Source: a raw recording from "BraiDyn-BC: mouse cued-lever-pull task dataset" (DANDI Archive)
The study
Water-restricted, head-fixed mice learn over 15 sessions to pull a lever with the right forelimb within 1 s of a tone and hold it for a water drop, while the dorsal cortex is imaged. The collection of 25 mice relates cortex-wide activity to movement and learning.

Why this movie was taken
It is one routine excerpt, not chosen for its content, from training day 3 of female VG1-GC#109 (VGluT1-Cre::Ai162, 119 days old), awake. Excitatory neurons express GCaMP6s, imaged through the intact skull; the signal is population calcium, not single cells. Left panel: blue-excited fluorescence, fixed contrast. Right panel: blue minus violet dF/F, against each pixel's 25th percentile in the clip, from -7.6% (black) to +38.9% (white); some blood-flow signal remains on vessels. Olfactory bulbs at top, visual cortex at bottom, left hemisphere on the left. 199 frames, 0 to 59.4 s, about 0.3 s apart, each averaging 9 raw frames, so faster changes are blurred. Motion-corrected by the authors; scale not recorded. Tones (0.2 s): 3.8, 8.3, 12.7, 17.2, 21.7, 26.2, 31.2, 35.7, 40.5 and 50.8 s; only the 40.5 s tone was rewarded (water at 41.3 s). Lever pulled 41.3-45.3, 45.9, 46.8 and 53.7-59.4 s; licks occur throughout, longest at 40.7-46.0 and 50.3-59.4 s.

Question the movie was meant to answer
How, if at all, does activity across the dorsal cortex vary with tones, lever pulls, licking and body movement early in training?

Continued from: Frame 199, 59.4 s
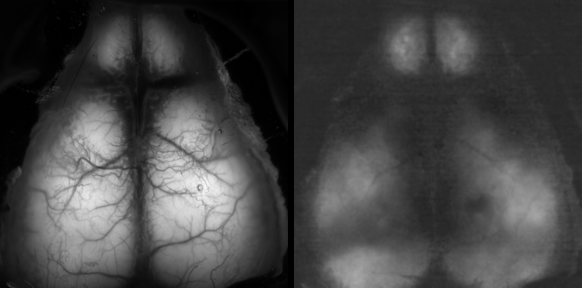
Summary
The awake dorsal cortex alternates between excitation and quiet as motor, somatosensory and visual areas engage through long-range, callosal and thalamic loops. Population GCaMP6s reports excitatory firing over about a second, so order within fast waves is only partly resolved. Several cycles in the first 27 s followed a sequence: medial frontal and retrosplenial cortex became active (7.5, 19.5, 24.3 s), most areas joined, activity narrowed to hindlimb/trunk and forelimb-orofacial cortex (9.0, 20.4, 25.5 s), then most cells fell quiet (9.9, 18.0, 27.0 s). These waves began around recorded lick bouts (7.7, 19.7, 24.3 s), and the shutdowns followed within about 1.5 s of their end, so self-initiated movement, sensory feedback and arousal probably drive the cycle. Neither licking nor the order was obligatory: a wave without licks rose and failed at 28.5-29.4 s, another lacked a frontal lead at 29.7 s, and the mouth-forelimb bands outlasted the limb areas at 36.3 s. Around the rewarded tone, broad excitation at 40.8 s became strong body-map activity by 41.7 s and surged again at 45.3-46.5 s. After a burst at 49.5 s, during the strongest body movement, probable barrel-forelimb and visual cortex dominated through the long pull, while limb areas stayed dim.

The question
The movie answers it partly. Body movement is the best predictor: over 2 s periods, hindlimb/trunk activity followed the load sensor closely (correlation 0.89), but medial frontal, barrel and visual cortex did so weakly (0.3-0.4). Lick onsets come next: orofacial cortex rose at 9 of 10 of the bouts that began after 6 s. Contact alone did not fix the pattern, since sensorimotor cortex was largely silent at 55.5 s with licks recorded. Tones had no consistent effect: rises near 12.7, 31.2 and 40.5 s coincided closely with lick onsets, and the other seven tones gave no average response. Small rises at 17.4, 21.9 and 26.4 s leave room for weak evoked movements. The best candidates are 31.2 s, just before a lick, and 40.8 s, which overlaps licking. Pulling did not fix the pattern either: limb cortex was strongly active at 41.7 s, when the body moved, but dim at 54.0-59.4 s, when it was nearly still. These are correlations, and one rewarded trial on one day cannot reveal learning.

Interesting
First, probable barrel and medial frontal cortex activate together within one hemisphere, left at 27.9 s and right at 10.5, 34.5 and 57.3-57.6 s. Across the clip their left-right imbalances rise and fall together (correlation about 0.8), and the pattern often appears when the body is nearly still. This could be a whisker sensorimotor loop driven by one-sided whisking. I am confident of the pairing, less of its cause. Whisker video, area mapping and unilateral whisker trimming would test it.

Second, the olfactory bulbs look out of step with cortex, but mostly because they trail it by 0.6-0.9 s: they are below baseline as cortex activates at 40.8 s and bright as it declines at 59.4 s. Sniffing that accompanies movement could drive them, since fast sniffing changes bulb output without added odour (PMC6306510); slow blood-flow residue could also add delay. The lag is fairly secure here, its cause is not. Recording breathing and controlling odours would test this.

Third, visual cortex stays active while sensorimotor cortex is silent at 56.4-57.0 s. This could reflect visual input, eye movement or an internal posterior state. I am confident of the pattern but unsure of its cause. Pupil and eye tracking, with and without darkness, could separate these.

